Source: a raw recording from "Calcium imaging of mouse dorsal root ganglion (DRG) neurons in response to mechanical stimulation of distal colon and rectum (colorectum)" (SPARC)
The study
The authors record sensory neurons in DRGs still connected to the colorectum ex vivo, apply mechanical and chemical stimuli to the colorectum, and map which neurons respond and where they lie.

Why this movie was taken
It is one of many recordings across mice, ganglia and stimuli, not chosen for what it shows, and may be uneventful. It shows the L6 DRG of a male mouse, 13.5 weeks, saline group. The file name gives the stimulus as mucosal shear (fluid flow along the colorectal lining); onset times are not recorded. VGLUT2 sensory neurons express GCaMP6f (brighter when calcium rises); only a small share of them serve the colon. Widefield. Top: fluorescence as deposited, reduced in size. Bottom: same field, aligned, each spot's rise over baseline relative to its surroundings (black none, white 7%), lightly smoothed; it hides field-wide changes, and focus shifts, movement or debris can light it up. Rings or crescents there when tissue shifts are probably dust on the optics. 180 frames, one in 10 of 1800 kept, so brief events can be missed. No time stamps (complete recordings last about 30 to 35 s); scale not recorded.

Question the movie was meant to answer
Do any neurons in this ganglion change calcium during the recording, and if so which, when and for how long?

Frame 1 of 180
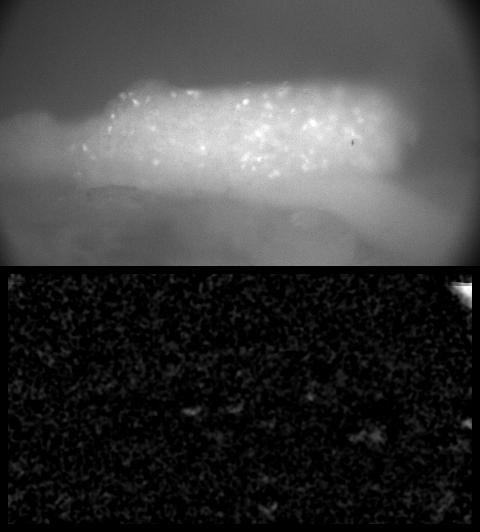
This L6 ganglion is a cluster of sensory cell bodies, each sending one branch to peripheral tissue and one to the spinal cord, continuous with the nerve tissue tapering from either end. In the few neurons that serve the colorectum, fluid shear on the mucosa would have to open mechanosensitive channels in the endings, directly or through signals from the epithelium. Spikes that travel to the ganglion and invade the soma open voltage-gated calcium channels there, and GCaMP6f reports the calcium entry. In other work on the same kind of preparation, single spikes usually raise a soma's fluorescence by more than 3%, and it returns to baseline within 1 to 2 s, so spikes closer together add up (PMC6513768). The recording asks which somata, if any, receive such spikes.

At this moment the ganglion looks at rest. Dozens of VGLUT2 somata stand out from a diffuse glow of deeper, out-of-focus cells and axons, but standing brightness may reflect indicator level, depth or resting calcium, and even a damaged cell's calcium load, so it does not identify active neurons. The rise-over-baseline map shows no convincing soma-sized signal: its faint patches within the ganglion are weak and irregular, with similar ones outside it, and the strong corner signal lies beyond the tissue, probably an edge or alignment effect. Whether shear has begun is unknown.

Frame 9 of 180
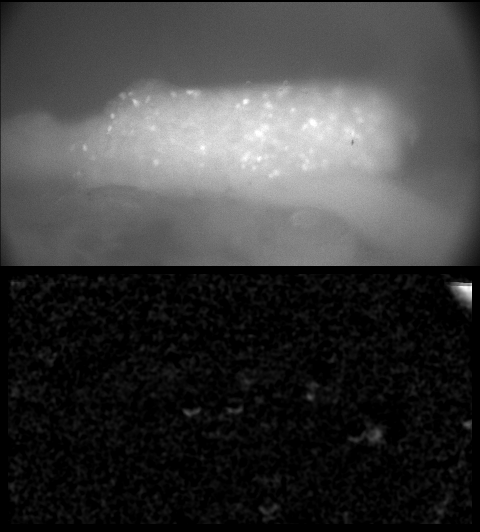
The ganglion's neurons still look quiet over this stretch, roughly 1.5 s if the recording has the usual length. No VGLUT2 soma shows the abrupt, cell-shaped GCaMP6f rise expected from a burst of spikes, and the bright somata keep their standing pattern.

Several faint patches stay in the same places, so they are not just random noise. The clearest, at the ganglion's lower margin near its blunt end, strengthens slightly and then weakens again. Its irregular, tailed outline matches no distinct soma. A deep neuron with slowly changing calcium could blur into such a patch, but a slight tissue or focus shift is at least as likely, because weak crescents, probably dust, persist elsewhere, including beyond the ganglion. A weaker pair of spots near a bright soma also holds without a clear onset.

Either shear has not begun, or it has not driven detectable firing in the somata visible here.

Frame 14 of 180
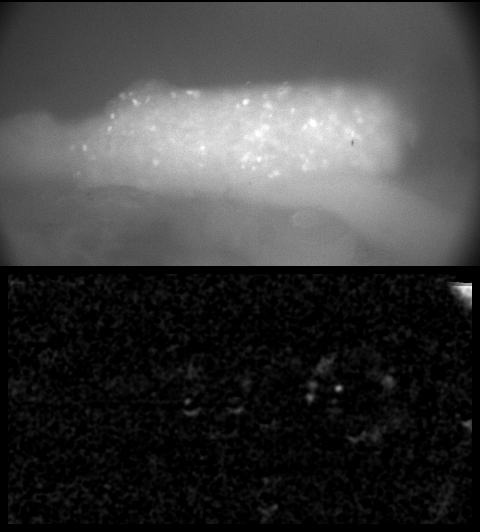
Two neurons, far apart in the ganglion, begin to take up calcium together, the first plausible activity in this recording. One lies toward the blunt end, beside the bright soma flanked by the earlier pair of spots. Its compact, soma-sized GCaMP6f signal appears at frame 10 and reaches about 4 to 5% over baseline by 13 to 14. The other lies nearly half a ganglion-length away, toward the tapering end, just above a dust crescent. Its spot emerges over the same frames and is weaker, about 2.5%. If real, this fits short spike trains adding calcium faster than pumps and buffers clear it, and a shared onset in two distant cells suggests a common drive.

The evidence is mixed. The image border shifts slightly against the tissue at frame 9, just before the onset, and broader, irregular patches appear toward the upper margin and the blunt end while the lower-margin patch fades. The tissue is probably moving or changing focus a little, perhaps because fluid flow is tugging the preparation, and that could also brighten a soma. The dust crescents barely change, however, so the shift is small. Persistence and decay in place will help decide.

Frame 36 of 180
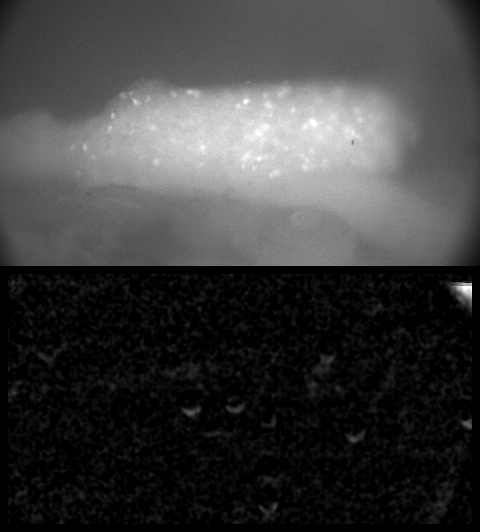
Two neurons have probably gone through a complete calcium transient together. The one toward the blunt end climbs to about 7% over baseline near frame 20, stays high to about 29, halves by 31 to 32 and is faint at 36. The one toward the tapering end follows the same course at roughly 2.5 to 3%, falling from about frame 30 and lost by 36. That makes about 4.5 to 5 s from first appearance, assuming the usual recording length. Neither cell is among the brightest somata, a reminder that standing GCaMP6f brightness does not predict activity.

Tissue shift alone explains this poorly, because both spots stay compact and fixed and rise and fall in step although they lie far apart. The pair beside the bright soma also brightens a little and fades late in the interval, but it was bright beforehand, so it adds less. Seconds of elevation suggest spike trains that stopped, after which pumps and exchangers cleared the calcium. The fall is less clean than it could be: the dust crescents sharpen slightly as the signals go, so movement may have hastened the apparent decline. A drive reaching both neurons, perhaps from the bowel, is likelier than two independent bursts, but whether it was shear cannot be told.

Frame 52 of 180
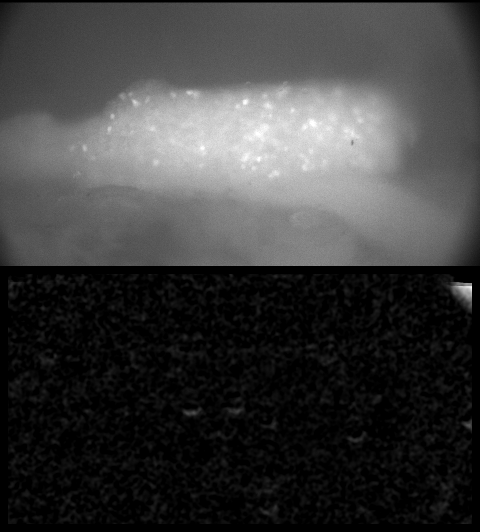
The ganglion's neurons are back at apparent rest, and over these roughly 3 s no soma shows a new, convincing calcium transient. Neither of the two neurons signals again once the first has lost its last trace by about frame 39, so if they fired, they have probably not produced another detectable burst.

An irregular patch near the ganglion's upper margin, toward the blunt end, lingers to about frame 49 and is almost gone by 52. A fainter, angular patch nearer the blunt end shows from frame 44 and fades without a sharp onset. Neither looks like a single soma filling with calcium, and the dust crescents weaken over the same stretch as the image border begins to move, so the tissue is probably drifting.

That drift helps with the two neurons. It carries the image border back through the small offset it had during their transient, yet neither soma lights up again. If tissue position had produced their signals, they might have returned; their absence modestly favours real calcium that has been cleared. No group of neurons responds together here, so there is still no sign of when shear begins.

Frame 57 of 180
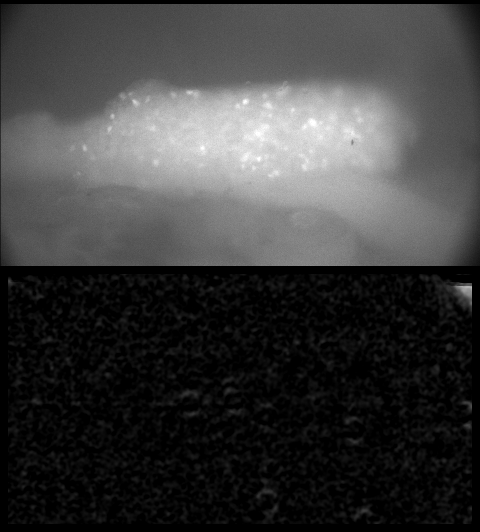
The ganglion's neurons stay at apparent rest for this stretch, just under 1 s if the recording has the usual length. No VGLUT2 soma shows a compact GCaMP6f rise, and the two neurons active earlier stay silent, so there is still no second detectable burst from either.

What changes is probably the tissue's position. The lower crescents weaken while matching upper arcs appear from about frame 55, pairing into broken rings. Several do this together, including ones beyond the ganglion, which neurons filling with calcium would not do; tissue shifting beneath fixed dust would.

The drift might come from fluid flow or bowel movement tugging on the attached nerve, but a slow relaxation of the preparation would look the same, so it does not date the shear. Any weak signal near these arcs now deserves extra caution.

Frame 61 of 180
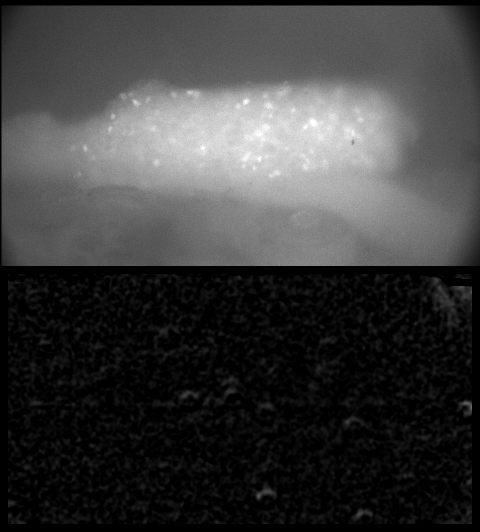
The ganglion's neurons remain at apparent rest over this stretch, a little under 1 s if the recording has the usual length. No VGLUT2 soma shows a compact GCaMP6f rise above the background flicker, so there is still no second detectable burst from the candidate neuron and no sign of a group response to shear.

The tissue, however, keeps moving. The lower arcs fade while the upper ones strengthen, inside and outside the ganglion alike, and the image border shifts relative to somata that hold their places, as expected if the recording is already stabilised on the tissue. This strengthens the earlier reading of drift beneath fixed dust. A faint bar at the ganglion's upper margin, toward the blunt end, appears around frame 59 and weakens by 61. Its flat shape, lying along the edge, suits tissue displacement better than calcium entering a rounded soma.

Continued drift could come from fluid flow, bowel movement or slow relaxation, and it still does not date the stimulus.

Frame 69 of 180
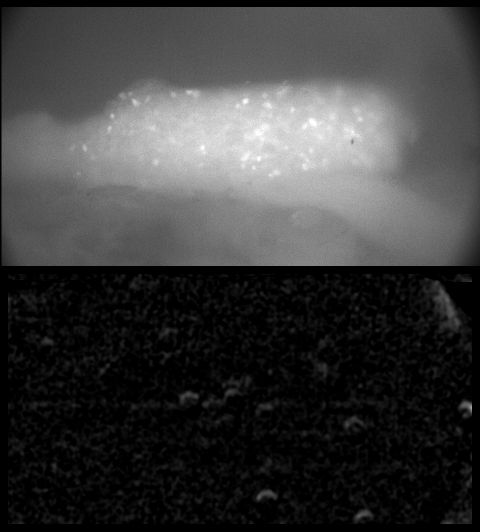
A neuron in the upper half of the ganglion, toward the blunt end, may be taking up a little calcium, but the evidence is weak. A small, diffuse patch in the GCaMP6f map builds up to about frame 63 and then holds, hardly changed, through 69, at least a second if the recording has the usual length. It lies where the irregular patch near the upper margin lingered earlier. A low, steady firing rate in an out-of-focus soma could look like this, its light scattered into a blur.

Tissue displacement explains it at least as well. A curved band just above it, at the ganglion's margin, strengthens and fades over the same frames, another patch nearer the blunt end comes and goes alongside it, and the probable dust arcs persist or sharpen inside and outside the ganglion, so drift has not ended. A patch that returns to the same place as the tissue moves, without a sharp onset or decay, is more like uneven tissue changing position or focus than a brief spike train. I would not count this as a response unless it rises clearly while the arcs are steady.

The other VGLUT2 somata keep their resting pattern, so there is still no group response that could mark when shear begins.

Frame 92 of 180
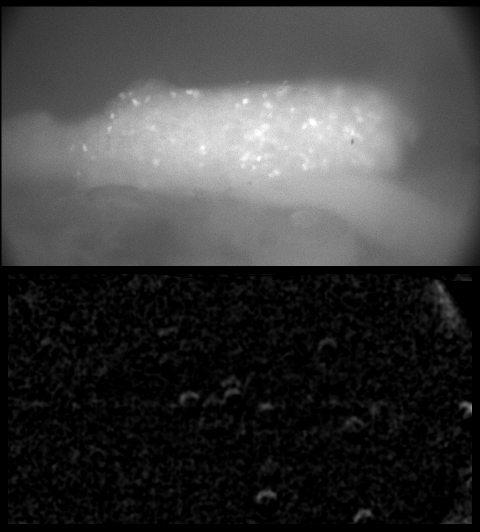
The ganglion's neurons remain at apparent rest across these roughly 4 s (assuming the usual recording length), with no abrupt, soma-sized GCaMP6f rise and no group response to shear.

The doubtful upper neuron now looks less convincing. Its patch lingers, slowly weakening, to about frame 84, but it never rises clearly and keeps changing outline instead of filling a fixed, rounded soma. The band above it meanwhile tightened into a crescent, clear at 84 and 92, like those outside the tissue. Tissue drift beneath dust therefore probably explains the band and perhaps the patch, though slow calcium clearance in a deep neuron cannot be excluded.

A faint spot nearer the blunt end appears at about frames 84 to 86 and is still there at 92, roughly 2% over baseline. The same place glowed as faintly around frames 30 to 37. It could be a small calcium rise in one intermittently active neuron, but it barely exceeds the background flicker and lies close to another drifting arc, so only further growth would make it a candidate.

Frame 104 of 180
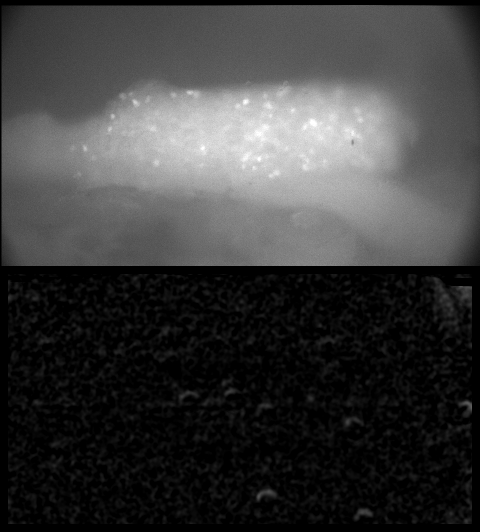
One neuron near the blunt end may have had a small calcium rise, making the faint spot from the last note a weak candidate rather than mere flicker. It stays in place, looks most compact and soma-like at frames 94 to 97, weakens from 98 and is lost by about 102 to 103. With its appearance around 84 to 86, that makes roughly 3 s if the recording has the usual length. A few spikes spread over that time, followed by calcium clearance, could produce this. The neighbouring arc stays nearly constant as the spot disappears, so drift alone fits less well, but the signal is so weak, about 2%, that noise or a local tissue shift remains possible.

A separate tiny spot strengthens to frame 104, farther from the blunt end and just below a bright soma. It is where the lower member of the early pair glowed, so it may be that soma's edge as easily as a cell of its own. The other VGLUT2 somata keep their resting pattern. The upper crescent flattens and the central arcs weaken, so slow tissue movement probably continues, with still no group response to date the shear.

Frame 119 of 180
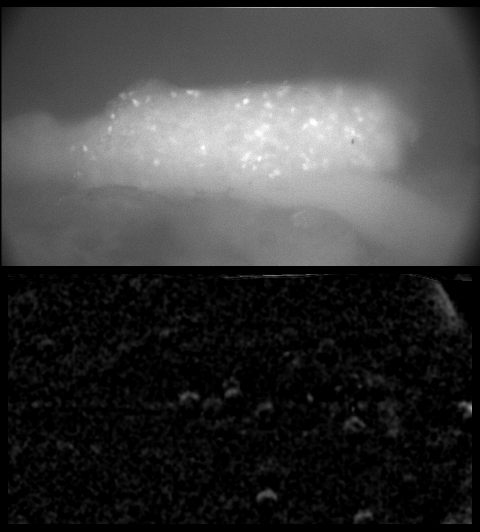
The ganglion is probably being displaced more quickly at the end of this interval, with no clear calcium response yet. Its somata look at rest through frames 107 to 111. The image border then begins to shift relative to the tissue by 118 and shifts further by 119, when several small spots and a broad, irregular patch appear together toward the blunt end. A volley of firing neurons could do this, but a signal also appears beside the dark fleck there, the arcs sharpen and the border moves, so displacement or defocus is likelier. Bowel movement or fluid flow might be pulling on the nerve, which alone does not establish shear onset.

The spot below the bright soma deserves watching. Weak from 107 to 111, it is compact at 117 and 118 and already a little dimmer at 119. Spikes could be adding calcium, and it peaks before the larger movement. But it keeps returning at the same rim, where the early pair glowed, as the tissue shifts, so it could well be the bright soma's displaced edge. At 119 a faint spot also reappears where the blunt-end neuron signalled early in the recording. Persistence or smooth decay after the tissue settles would favour calcium.

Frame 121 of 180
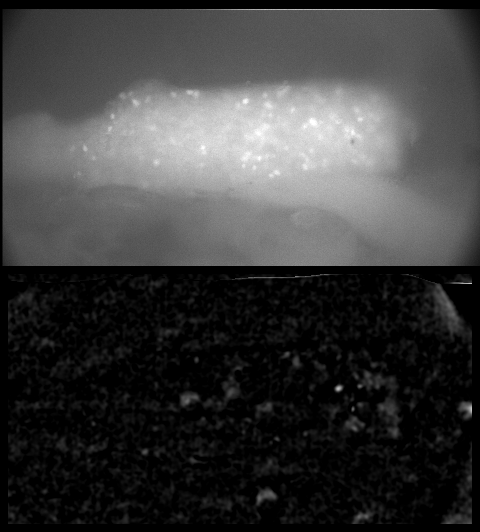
The blunt-end neuron that signalled early in the recording is probably firing again. It sits between the large bright soma and the dark fleck, and its compact, soma-sized GCaMP6f signal returns to the same place: faint at frame 119, clear at 120 and strong at 121, nearly 6% over baseline in about 0.35 s, assuming the usual recording length. Spikes arriving faster than the soma can clear calcium would give such a climb. Its early partner toward the tapering end brightens over the same frames, to about 2.5%, as if both were being driven once more.

The tissue is still moving, however: the border shifts further, the dust crescents blur into patches, one of them around the partner, and the broad patch near the blunt end strengthens. Displacement or refocusing could sharpen a soma too, but the blunt-end neuron outpaces the small spots around it, which favours calcium. Smooth decay in place would settle it.

The spot below the bright soma fades as these rise, so it was more probably a displaced edge or a very brief event than sustained firing. A shared onset would suit a stimulus reaching both neurons, but does not show that it was shear.

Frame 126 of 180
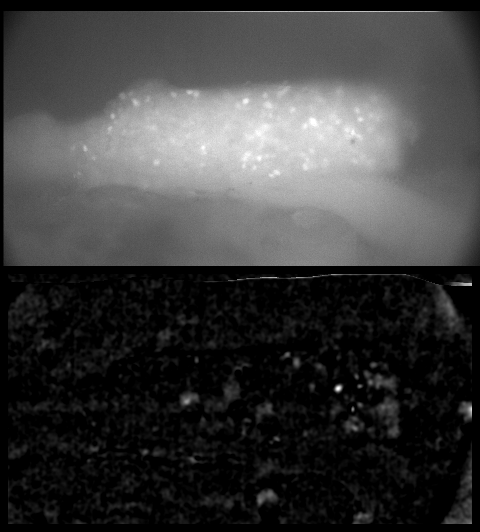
The neuron between the large bright soma and the dark fleck keeps gaining calcium, its GCaMP6f signal climbing from nearly 6% over baseline at frame 121 to about 8% by 125 to 126. Its spot stays compact and fixed for about 0.9 s (assuming the usual recording length). After one short burst the signal would probably be falling by now, so if this is calcium, the neuron is probably still firing, with entry outpacing removal by pumps and exchangers. In other work, some colorectal afferents fire throughout a sustained stimulus. Its partner toward the tapering end also holds a rise of about 4%, though a displaced dust patch now overlaps it.

A sustained rise is also what displacement would give. The blunt-end patch and nearby small spots persist alongside it, and the border creeps further, so the tissue has not returned to its earlier position. A soma shifted into sharper focus would stay bright just as long. Its lead over its neighbours, and its rise in the same place early on, when the tissue moved far less, favour calcium, but only decay while the tissue stays displaced, or persistence as it returns, would separate the two.

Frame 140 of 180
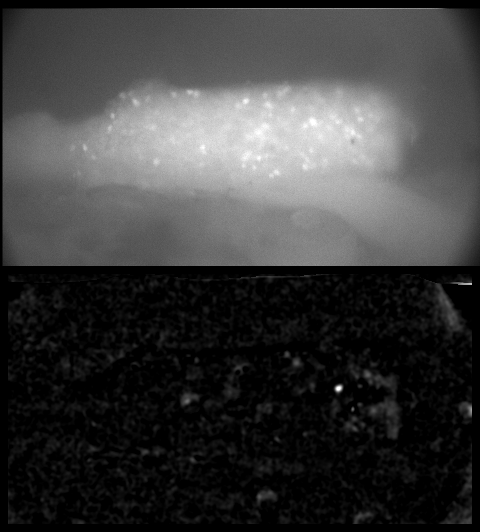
The neuron between the large bright soma and the dark fleck is probably holding raised calcium, and the case for real activity is now stronger. Its GCaMP6f signal stays compact and fixed, on a plateau of 8 to 9% over baseline through frame 140, about 3.5 to 4 s after it appeared if the recording has the usual length. Meanwhile the small spots and broad patch toward the blunt end hold until about 138, then weaken at 140 as the image border shifts partly back. Persistence while the tissue returns is evidence against movement, just as decay during displacement would have been.

Continued spiking, with calcium entry offsetting removal, would explain the plateau best, although slow clearance after an intense burst is possible. The return is incomplete, so focus still matters. The partner toward the tapering end stays raised as well, at about 4 to 5% and then nearer 3% at 140, but the dust patch over it makes its level uncertain. Two neurons holding calcium together would suit a sustained stimulus, though nothing here shows that it is shear.

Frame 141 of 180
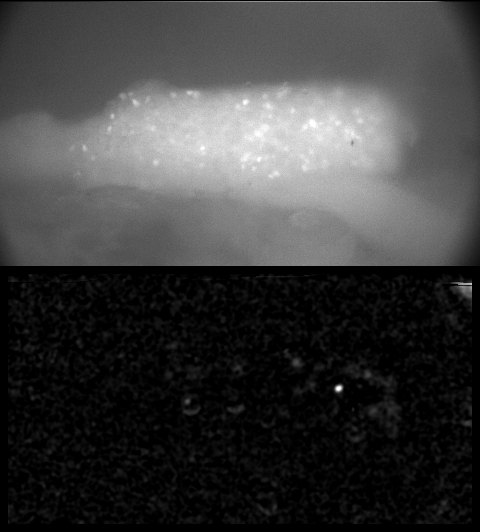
The neuron between the large bright soma and the dark fleck is very probably holding raised calcium, because its signal survives a rapid change in the tissue's position. Within about 0.2 s, assuming the usual recording length, the image border moves most of the way back, the fleck sharpens and the dust patches return to thin crescents. The spot by the fleck almost vanishes and the broad blunt-end patch fades, which marks them mainly as products of displacement or defocus. The neuron's compact GCaMP6f signal does not fall at all, as calcium filling a soma would not.

The partner toward the tapering end passes the same test. As the dust patch over it thins to a crescent, a compact spot of nearly 3% is left just above, where it signalled early on, and no other dust ring leaves such a spot. So two distant neurons are probably holding calcium together.

Continued spiking remains the likeliest cause, but slow clearance after an intense burst could also span one frame step. A weak, rounded spot toward the upper margin also persists, though it is too faint and diffuse to call a third active neuron. The snap back could follow bowel movement or a change in flow, but does not date the shear.

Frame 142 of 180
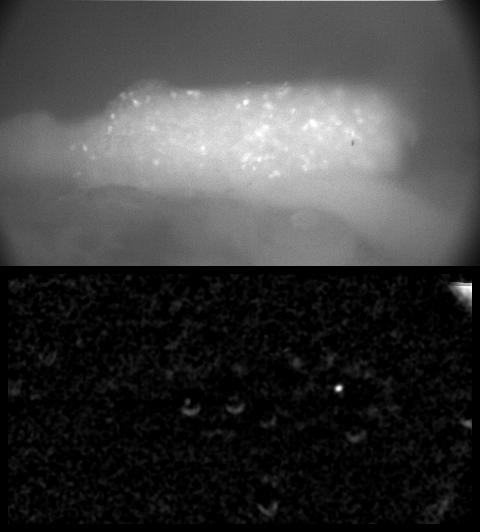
The neuron between the large bright soma and the dark fleck still holds raised calcium, and the case against a movement artefact is stronger again. Its GCaMP6f signal stays compact, in place and about as bright, while the broad blunt-end patch fades almost into the background flicker, so the neuron no longer shares its elevation with the tissue around it. If displacement had merely brought this soma into focus, its signal should have dropped too.

The tissue is still moving: the crescents sharpen along their lower sides, inside and outside the ganglion, as they did early in the recording, so it may be passing its position just before the displacement rather than simply returning to it.

Raised calcium has now lasted roughly 4 s, assuming the usual recording length, which suits continued spiking or slow clearance after an intense burst. The partner toward the tapering end is still visible above its crescent but dimmer, a little over 2%, so it has probably begun to clear its calcium. The weak spot toward the upper margin dims slightly.

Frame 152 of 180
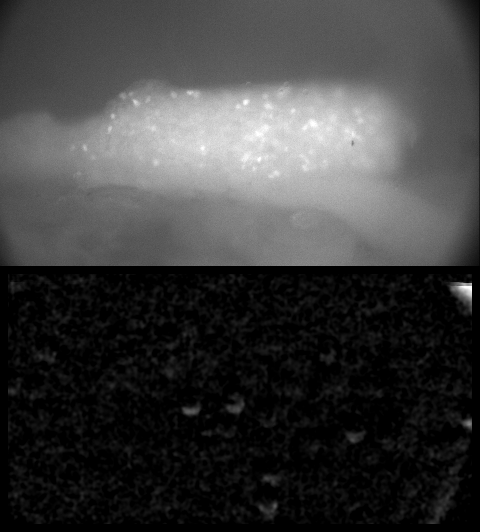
The neuron between the large bright soma and the dark fleck has probably stopped firing and is clearing its calcium. Its GCaMP6f signal falls smoothly in place: clearly dimmer by frame 144, faint at 147, barely visible at 149 and lost by 150 to 152, about 1.5 s in all at the usual recording length. The dust crescents stay nearly steady meanwhile, and the fall follows the tissue's snap back instead of coinciding with it, so refocusing explains it poorly. The partner toward the tapering end decays alongside it and is gone by about 148, whereas the displacement-born spots vanished within a frame or two of the snap back.

In other work on this kind of preparation, somatic GCaMP6f returns to baseline within 1 to 2 s of a spike (PMC6513768), much as here, which makes slow clearance an unlikely cause of the long plateau; the neuron was probably spiking for most of those 4 s. Its activity began as the tissue was displaced and ended just after it returned, and the early joint event also began with a small shift. Shear flow could have caused both firing and movement, or the pull itself could have excited axons or somata, but chance overlap remains possible. No further soma joins the two.

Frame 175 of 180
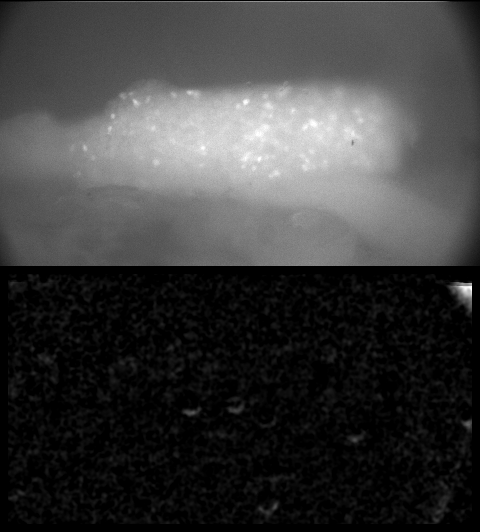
A third neuron probably fires, more weakly and briefly. Its compact GCaMP6f spot lies below the line between the large bright soma and the dark fleck, about three spot-widths from the neuron that held the long plateau, so it is a different cell. It appears from about frame 160, peaks near 166 at roughly 4% over baseline, is faint again by 171 and nearly gone by 173 to 175, about 2 to 2.5 s at the usual recording length. The rise takes about a second, so several spikes adding up, then calcium clearance, fit better than a single spike.

The tissue only drifts slowly meanwhile: the dust crescents thin gradually and do not rise and fall with the spot, so movement is an unlikely cause. This cell shows no comparable rise earlier, including during the two joint events, and the two neurons active then stay silent now. Its drive is therefore probably separate: it may be spontaneous, may serve another tissue, or may answer a later phase of the stimulus.

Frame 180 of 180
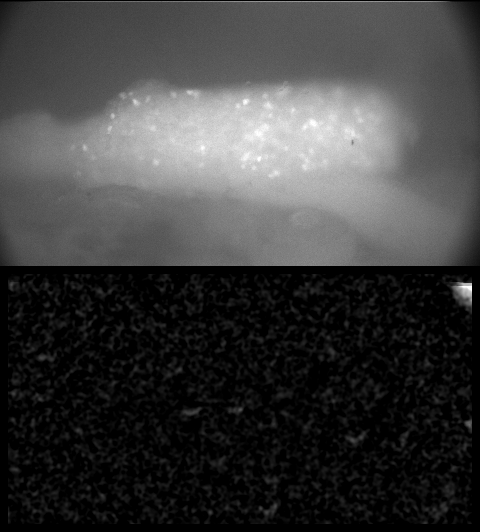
The ganglion's neurons end the recording at apparent rest. Over this last stretch, a little under 1 s at the usual recording length, no soma shows a clear new GCaMP6f rise. The third neuron keeps at most a trace, about 1% over baseline, and the two that fired together stay silent. The stronger flicker in the last frame covers tissue and empty background alike, so it is probably noise, perhaps because smoothing has fewer frames to average at the end. The dust crescents persist, slightly weaker.

So the best answer is sparse activity. The neuron between the large bright soma and the dark fleck very probably fired twice, at frames 10 to about 38 and 119 to 150, and a weaker partner toward the tapering end rose and fell with it both times. A third neuron probably fired on its own around 160 to 173, and the rise near the blunt end at about 84 to 102 is doubtful. Few responders would suit a ganglion in which few neurons serve the colon. The two joint events suggest a shared, perhaps bowel-borne, drive, but without onset times, shear-evoked and spontaneous firing cannot be separated.

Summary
Sensory neurons in this L6 ganglion carry spikes from endings in peripheral tissue toward the spinal cord. Spikes that invade the soma open calcium channels there, GCaMP6f reports the entry, and pumps and exchangers then clear the calcium. Through most of the recording the visible VGLUT2 somata stayed at apparent rest.

Assuming 30 to 35 s in all, two neurons nearly half a ganglion-length apart rose and fell together twice. The stronger, between the large bright soma and the dark fleck, gained about 7% at roughly 2 to 7 s (frames 10 to 38) and 8 to 9% from about 20 to 23 s, holding for about 4 s and clearing by frames 150 to 152. Its partner, toward the tapering end, followed at roughly 3% and 4 to 5%. A third neuron rose alone, to about 4%, at frames 160 to 173. A doubtful 2% rise near the blunt end came at frames 84 to 102. The tissue shifted slightly at frame 9, drifted slowly, then shifted further around frames 118 to 141, overlapping the second joint event. The ganglion ended at apparent rest.

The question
The movie answers in large part. One neuron very probably changed its calcium twice, for about 5 s and then 5 to 6 s. The second time it stayed bright at 141 while the tissue snapped back, then decayed smoothly between 143 and 150. A second neuron, weaker and beside a dust ring, probably did the same in step. A third, in a different place, probably fired once for 2 to 2.5 s. The 84 to 102 event is doubtful. In another recording of this ganglion at the same focal layer, probably during distension, the first two positions also brighten together, once while the tissue hardly moves, so they are very probably real neurons responding to bowel stimulation. Without onset times, these frames cannot say whether shear caused their firing here. Brief events between kept frames, and field-wide changes that the map hides, could have been missed.

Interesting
First, two distant neurons fired together, twice, and both onsets came with a shift of the tissue. Flow or bowel movement might have excited their endings while tugging the nerve, or the pull itself might have excited their axons. The timing is fairly secure, its cause unknown; slow drift in between, of several times the first shift, excited neither. Filming bowel and ganglion together, and gently pulling the nerve without flow, would test this.

Second, the stronger neuron held a plateau for seconds, then fell within about 1.5 s, close to the 1 to 2 s reported for somatic GCaMP6f to return to baseline (PMC6513768). That probably means sustained spiking with an abrupt stop, perhaps in a slowly adapting afferent. If the pair answers both shear and distension, it would fit the muscular-mucosal class, 18% of L6 colorectal afferents in that study. Full-rate traces with timed shear and stepped distension on the same cells would show it.

Third, none of the likely responders was among the brightest somata at rest. Standing brightness may reflect indicator level, depth or a damaged cell's calcium load more than responsiveness. With so few responders, confidence is low; comparing baseline with response across many ganglia, plus a viability dye, would test it.

